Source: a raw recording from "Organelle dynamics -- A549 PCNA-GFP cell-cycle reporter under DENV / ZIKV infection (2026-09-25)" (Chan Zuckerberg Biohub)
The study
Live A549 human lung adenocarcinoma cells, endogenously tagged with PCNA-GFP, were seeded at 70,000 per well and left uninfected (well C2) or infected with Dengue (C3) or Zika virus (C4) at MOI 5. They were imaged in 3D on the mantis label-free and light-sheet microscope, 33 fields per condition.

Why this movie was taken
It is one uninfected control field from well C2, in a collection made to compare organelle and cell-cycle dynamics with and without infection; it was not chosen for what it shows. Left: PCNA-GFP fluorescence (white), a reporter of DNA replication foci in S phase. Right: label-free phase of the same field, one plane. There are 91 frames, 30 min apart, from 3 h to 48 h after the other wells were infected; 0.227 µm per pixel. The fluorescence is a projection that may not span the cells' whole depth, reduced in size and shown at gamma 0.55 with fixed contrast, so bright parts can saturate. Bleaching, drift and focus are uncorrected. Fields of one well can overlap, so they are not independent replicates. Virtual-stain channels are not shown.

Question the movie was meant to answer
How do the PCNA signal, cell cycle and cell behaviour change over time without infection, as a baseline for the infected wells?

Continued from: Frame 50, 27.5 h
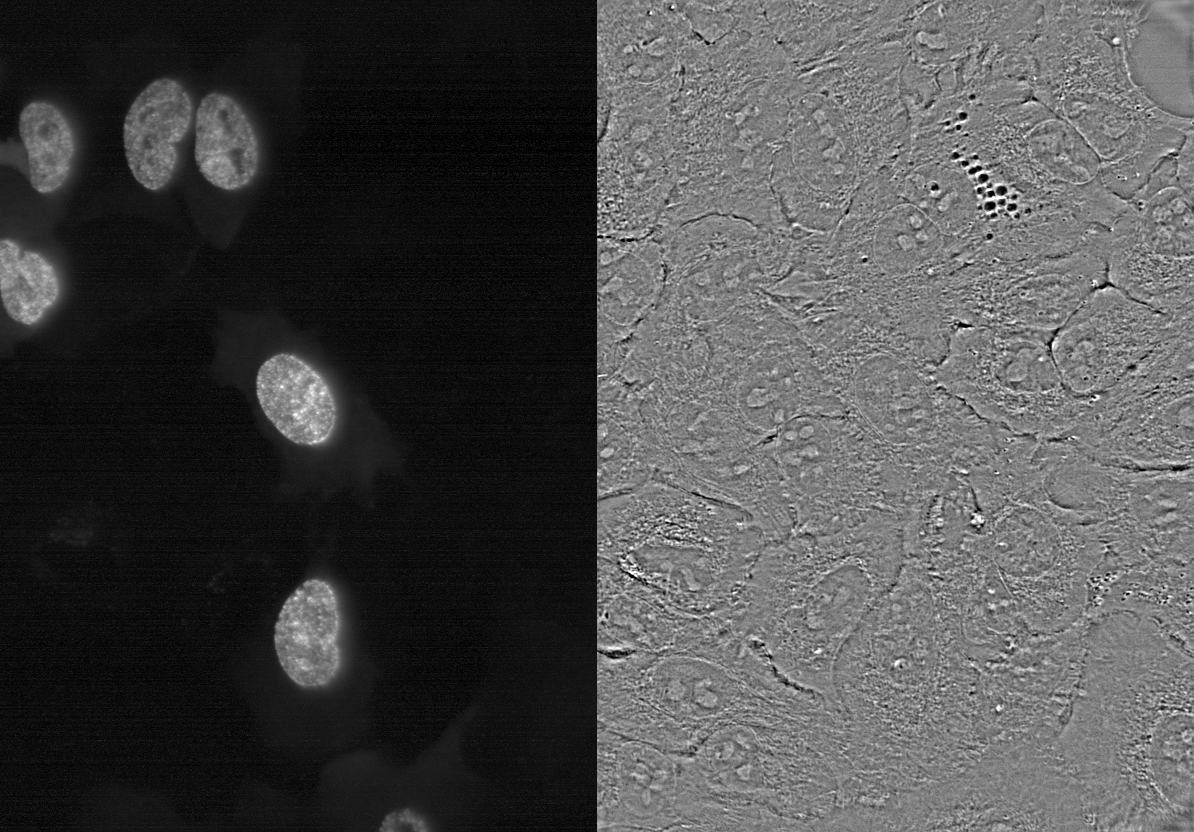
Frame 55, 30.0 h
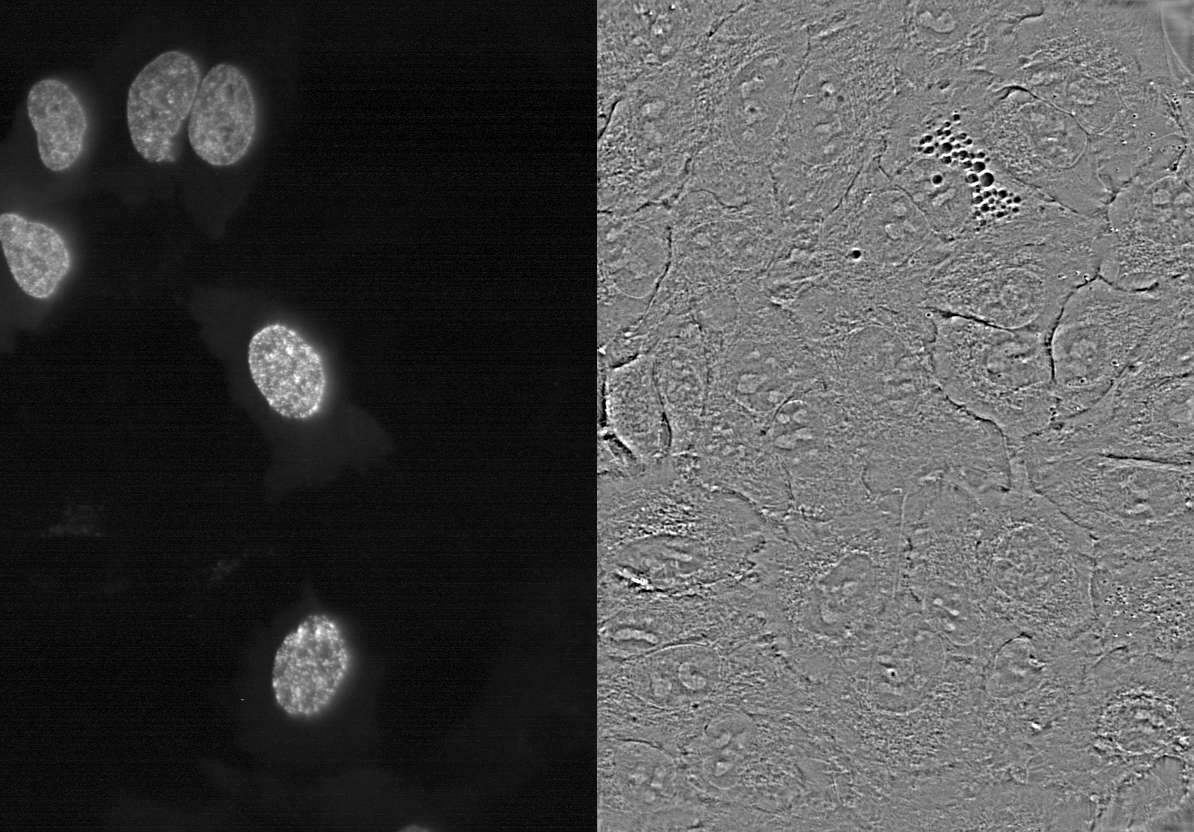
The first daughters, 12 to 13 h into S phase, are shifting from mid toward late S. From 29 h the upper nucleus trades its broad PCNA patches for sharp, bright foci and a beaded rim, and the lower gathers larger clusters, strongest near one pole. Clamps are probably now concentrated on late-replicating heterochromatin; smooth PCNA, marking S-phase exit, has not appeared.

The later daughters move toward mid S: their nucleolar gaps largely fill by 30 h, and one gains a punctate rim. In the left-edge pair, the lower nucleus fills with fine foci and the dimmer upper one still has puncta, so its earlier smoothing was not an exit from S.

Among unlabelled cells, one near the left edge rounds abruptly at 29 h, with separate thick bodies there at 29.5 h, possibly a division. Another, at the lower right, retracts on fibres at 28.5 to 29 h, then respreads by 29.5 h; without resolved chromosomes, mitosis is unproven. The vacuolated cell keeps its vesicles, and neighbours nearly close the remaining upper gap.

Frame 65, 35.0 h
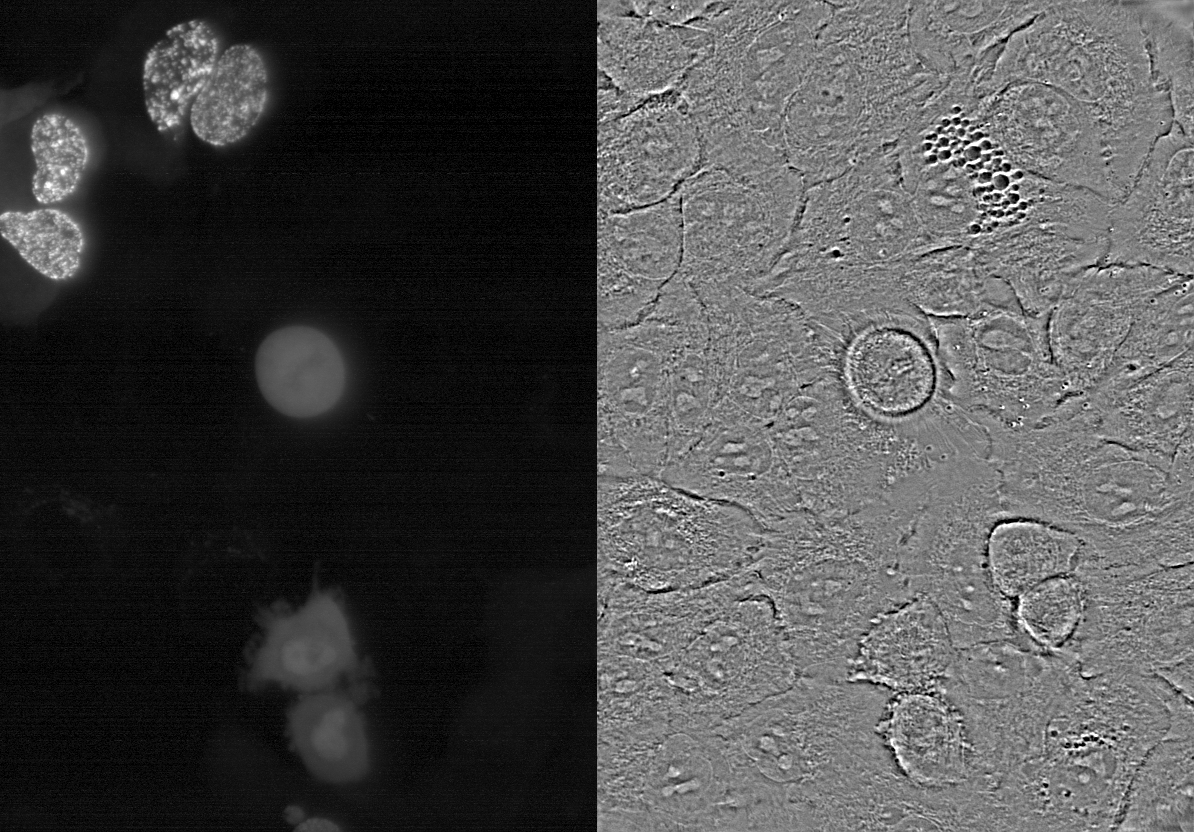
The first daughters finish S phase and enter mitosis, 22 and 23 h after their mother did. Their PCNA condenses into large late-S clusters, then turns smooth with clear nucleolar gaps by 31.5 h in the lower cell and 32.5 h in the upper, where a few foci mark the last clamps. S phase thus lasted about 15 h in both, and G2 about 2 to 2.5 h. At 34 h the lower cell retracts as PCNA leaks from its dimming nucleus, suggesting envelope breakdown; by 35 h two blebbing daughters are re-importing it. Its sister is now round on retraction fibres, with PCNA dispersed and a faint bar in both channels, probably the metaphase plate. This independent mitosis makes failed cytokinesis very unlikely.

One later daughter reaches coarse late-S clusters while its sister keeps finer foci, so their staggered start persists. In the left-edge pair, however, the upper nucleus, second into S, now has the coarser foci. At the lower edge the probable micronucleus returns to view at 34.5 h beside its nucleus.

Unlabelled cells divide too: at 33 h one is in anaphase, with two separating chromosome sets resolved. Others round at 31 and 34.5 h and are doublets half an hour later.

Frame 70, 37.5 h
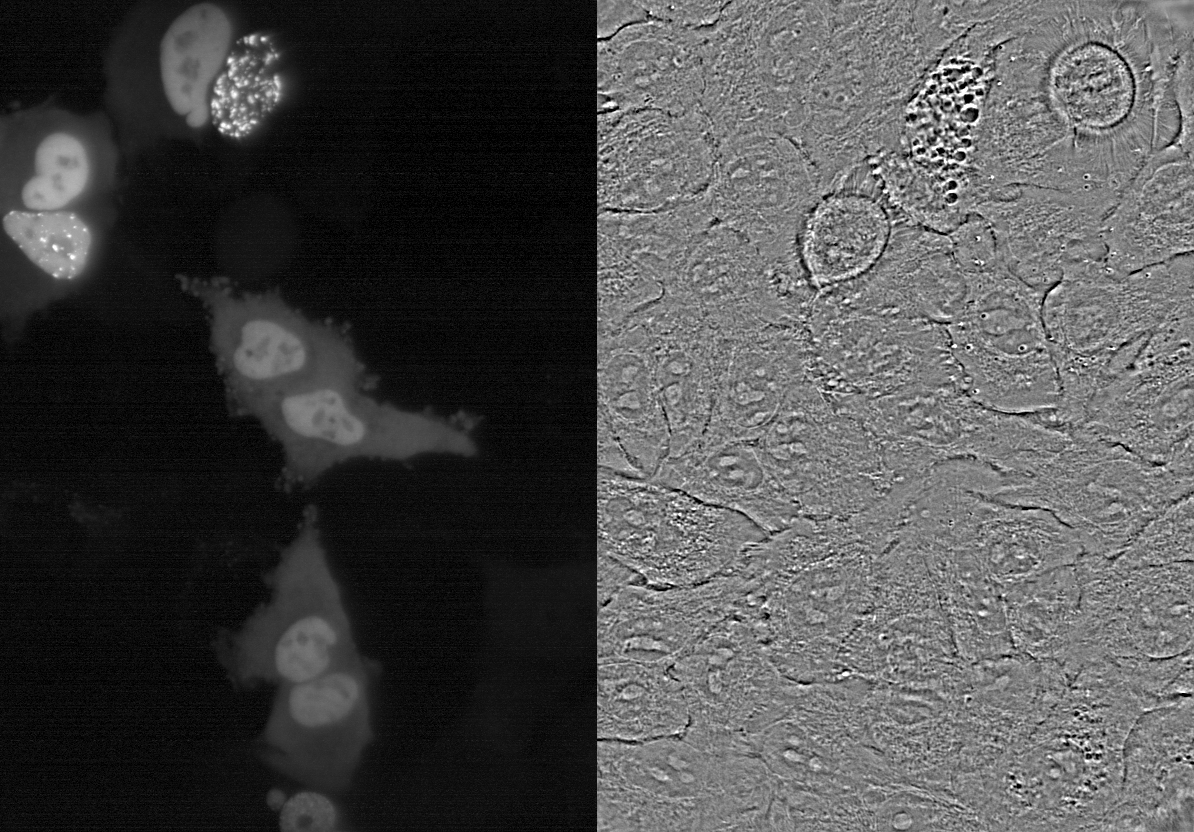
The remaining older S-phase nuclei finish replicating, but sisters do not all keep the order in which they began. In the left-edge pair, the upper nucleus entered S about 1 h after its sister, yet trades coarse PCNA foci at 36 h for a nearly smooth signal at 36.5 h, while the lower still has a few foci at 37.5 h. Their S phases therefore differ, about 14 h against at least 16 h. The later daughters keep their stagger: the first clears its foci between 35.5 and 36.5 h, after about 15 h of S phase, while its sister still holds large late-S clusters, as its later start predicts. Once late S ends, most clamps unload within about an hour.

The metaphase cell divides by 35.5 h. Its daughters have flattened and re-imported PCNA by 36 h, and clear nucleolar gaps mark early G1 in both new pairs. At the lower edge the probable micronucleus stays beside the giant cell's progeny nucleus.

The unlabelled vacuolated cell rounds at 36 h, then respreads beside a granular, vacuole-poor body, possibly an unequal partition of vacuoles at division. Two other unlabelled cells are round at 37.5 h, probably mitotic.

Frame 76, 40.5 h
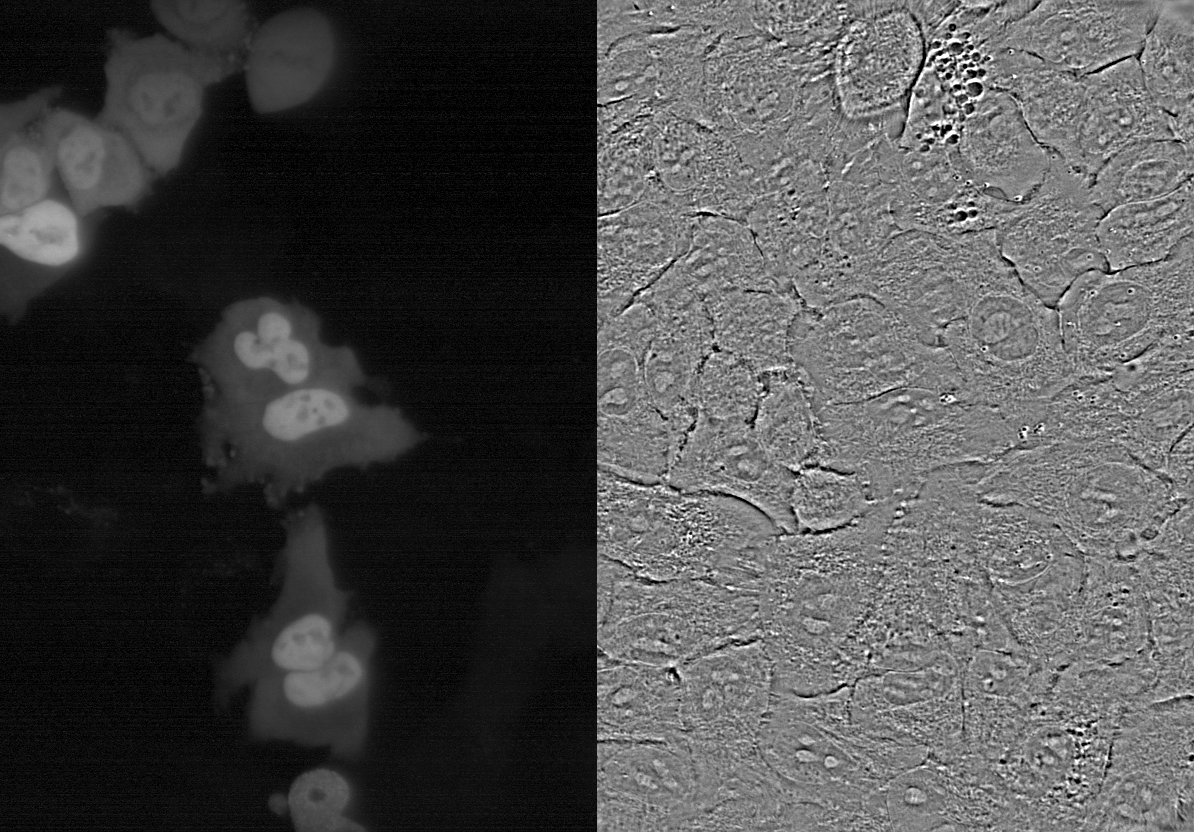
The older labelled cells move through G2 into mitosis, completing the cycles I have followed. In the left-edge pair, the upper cell is round at 38.5 h with PCNA dispersed around a faint bar, probably the metaphase plate. By 39 h it has two daughters, whose nuclei slowly re-import PCNA. One later daughter releases PCNA as it rounds at 39 h and divides by 39.5 h. Its sister sheds its last foci by about 39 h and is rounded by 40.5 h. From their mother's envelope breakdown to their own, these cycles last about 23 and 24.5 h, with a G2 of roughly 1.5 to 2.5 h. The left-edge partner, first into S phase but last out, clears its foci by about 38 h and stays smooth at 40.5 h, so it has fallen at least 2 h behind its sister.

The newest pairs remain in G1 after 5 h. One nucleus becomes deeply three-lobed, perhaps through a mitotic segregation error, a weak lamina or cytoskeletal squeezing; this is not division.

Unlabelled cells form two probable division doublets at 38.5 h, and two more are round at 40 h, one with a visible metaphase plate.

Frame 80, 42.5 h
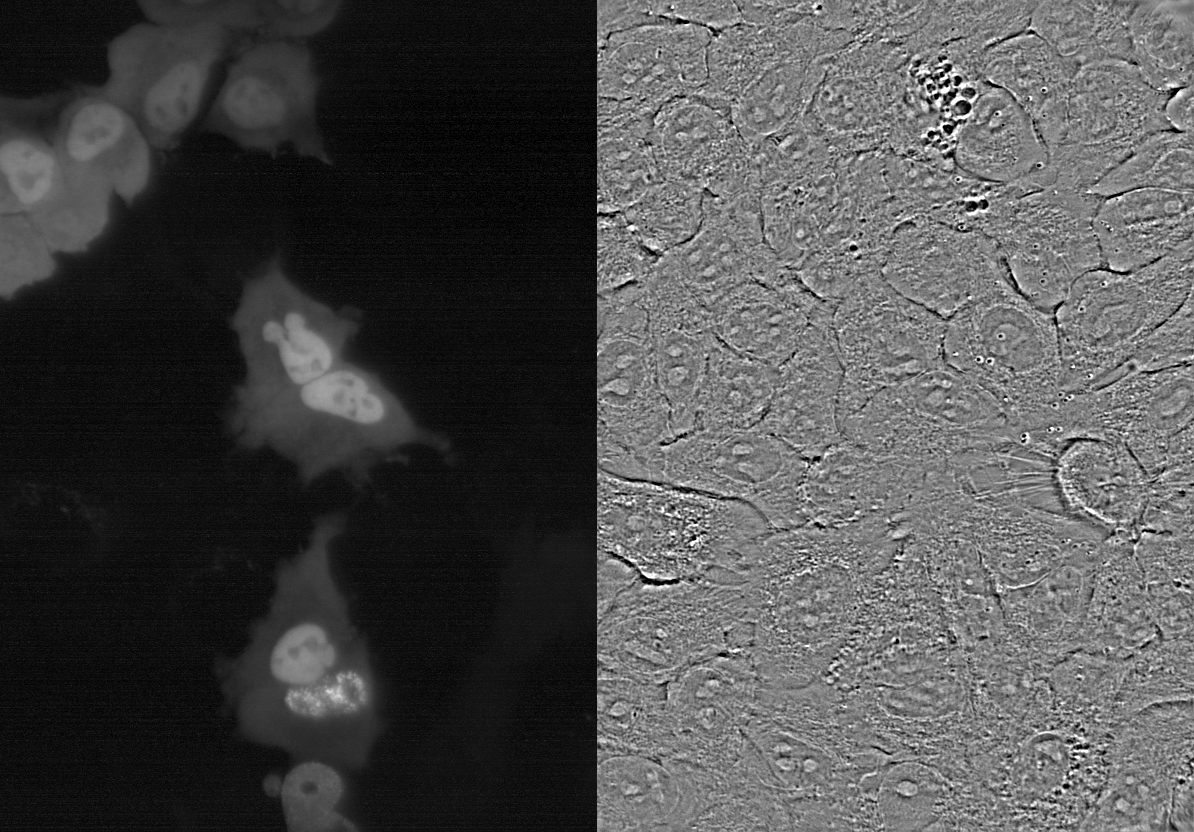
One labelled nucleus of the lowest newest pair switches abruptly from smooth PCNA at 42 h to bright foci at 42.5 h. It has probably entered S phase, about 7.5 h after division, as clamps load onto DNA. The foci are sharper than when its mother entered S, but about as strong and broad as those of the left-edge pair at 22.5 to 23 h, so an ordinary entry is likelier than DNA damage, which PCNA alone cannot exclude. Its sister and the other new pair stay smooth, so G1 is running at or beyond the 4 to 7 h seen last generation; crowding could contribute. In the lobed nucleus two lobes shrink as the main one lengthens, suggesting connected lobes exchanging contents.

The cell rounded at 40.5 h divides by 41 h, and a daughter respreads and re-imports PCNA. The lagging left-edge cell turns mottled at 41.5 h, perhaps as chromosomes condense, disperses its PCNA at 42 h and probably forms two daughters by 42.5 h; its G2 lasted about 3.5 to 4 h.

An unlabelled cell rounds on retraction fibres at 42.5 h, probably mitotic.

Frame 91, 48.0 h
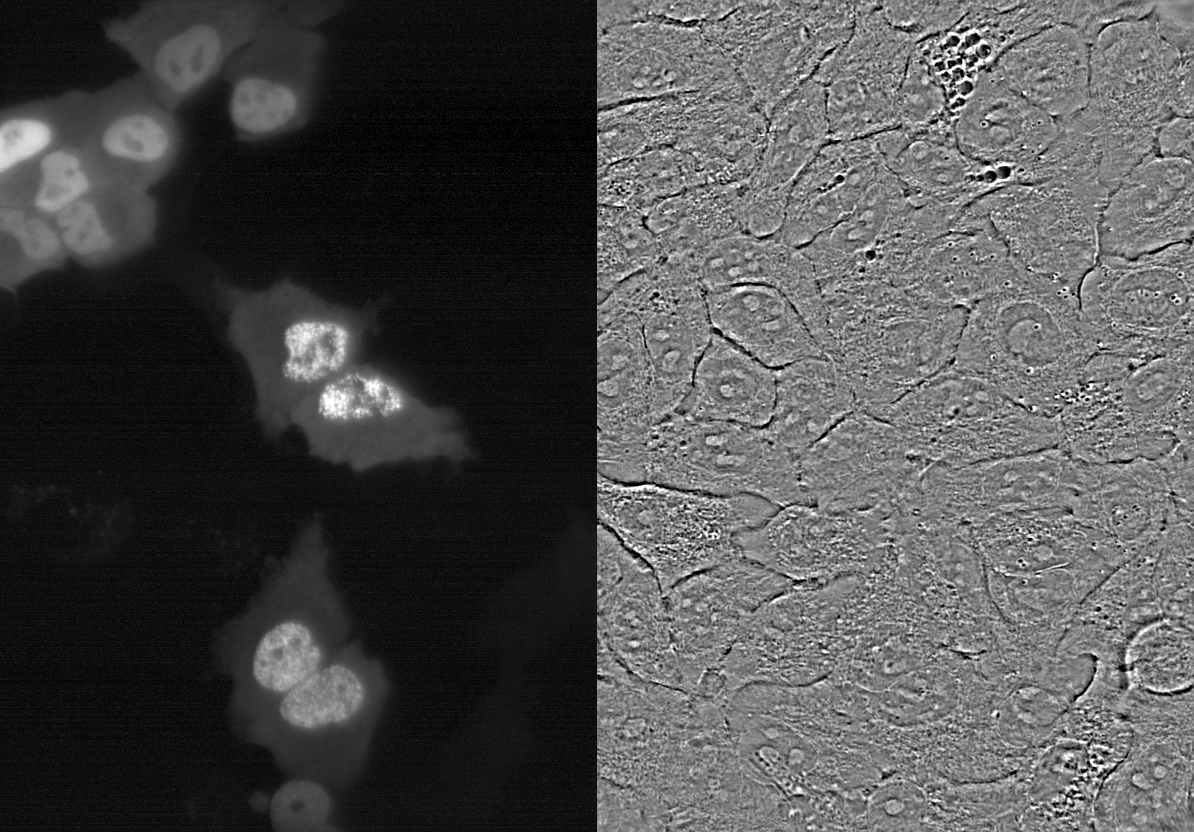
The newest generation leaves G1 and starts replicating DNA, sister by sister. In the lower pair, the second nucleus gains foci by 43.5 h, about an hour after the first. In the central pair, the lobed nucleus rounds into a kidney shape, then abruptly trades smooth PCNA for foci at 46.5 h that are intense by 47 h; its sister follows by 48 h. All four nuclei enter this way, and in the lower pair the foci soften into the fine mottle of early S as the nuclei enlarge, which argues against DNA damage.

G1 thus lasted roughly 7.5 to 12.5 h, against 4 to 7 h in their mothers' generation, where a left-edge cell also took at least 6.5 h. Daughters born at the left edge from 39 h on are still smooth after 5.5 to 9 h. The sheet is now almost gap-free, so crowding may slow S-phase entry, though nutrient depletion or accumulated light exposure could too, and only four completed G1s are counted.

At the left edge, two dim nuclei re-import PCNA, confirming the lagging cell's division. Another labelled nucleus enters there with large late-S foci at 46 to 46.5 h and is bright and smooth by 47 h, so it has just finished S phase. Unlabelled cells still round up at 43.5 and 48 h, and one is in anaphase at 46.5 h with separating chromosomes resolved, so confluence has not stopped mitosis.

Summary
PCNA marks the cell cycle here because clamps gather at replication sites in S phase, spread diffusely through the nucleus in G1 and G2, and escape into the cytoplasm when the envelope breaks down. Only a few cells carry strong tag, so I followed mainly two neighbours and their descendants. Both founders were in early S at 3 h. Their PCNA moved from fine foci to large late-S clusters, turned smooth in G2, and dispersed at mitosis by 12 and 16 h. Their four daughters entered S between 16.5 and 23.5 h after a G1 of 4 to 7 h, replicated for about 15 h, and spent about 2 h in G2. They divided between 35 and 41 h, completing cycles of about 22 to 24.5 h. Four granddaughters began S between 42.5 and 48 h after a longer G1. Meanwhile unlabelled cells rounded and divided, and the patchy sheet spread and became almost gap-free.

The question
The movie answers it partly. Within labelled cells the baseline is clear: early-S mottle at 3 h, mid-S foci at 27.5 h, late-S clusters beside smooth nuclei at 37.5 h, and new S entry at 48 h. Divisions, as at 16.5 h, continue to the end, with unlabelled anaphases resolved at 33 and 46.5 h, and cells spread until the sheet is nearly confluent. No obvious cell death appears, and no lasting arrest among the two founders' fully tracked descendants. However, cycle times come from a handful of related cells, most cells lack usable PCNA signal, and many unlabelled mitoses are inferred from rounding alone. Bleaching and focus prevent reading PCNA amount from brightness. A baseline needs the other fields, and infection effects cannot be judged here.

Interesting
1. G1 lengthened from 4–7 h in the four daughters to roughly 7.5–12.5 h in the four granddaughters that entered S. I am fairly sure of these times, but less sure of a general trend, since a left-edge cell of the earlier generation already took at least 6.5 h. Crowding, nutrient depletion or light exposure could explain it; in other human lines, DNA damage in the mother also lengthens the daughters' G1 (PMC6423720). S entry itself looked ordinary. Varying density, medium and light dose, with γH2AX staining, would separate these causes.

2. Sisters entered S 1 to 2.5 h apart. Two pairs kept that stagger through an S phase of about 15 h, but the left-edge pair reversed it: the nucleus that started second finished first, about 14 h against 16.5 h. In other human lines S phase is the least variable phase, and phase lengths are largely independent of one another (PMC6423720), which fits. My confidence is moderate, with three pairs. A CDK2 sensor with PCNA across many sisters would test whether inherited p21 or cyclin differences set the gap.

3. A small PCNA-filled body lies beside a lower-edge nucleus at 26 h and again from 34.5 to 48 h, probably a persistent micronucleus. An overlapping field of the same well shows the giant cell dividing three ways by 21 h, and this nucleus is among its progeny. It began S at 26.5 h but had not divided by 48 h, so a multipolar mitosis may have left it slow or stalled. I am fairly confident of the lineage, but not of DNA content or arrest. Live DNA, lamin and centromere labels would show what the body contains and whether it replicates.

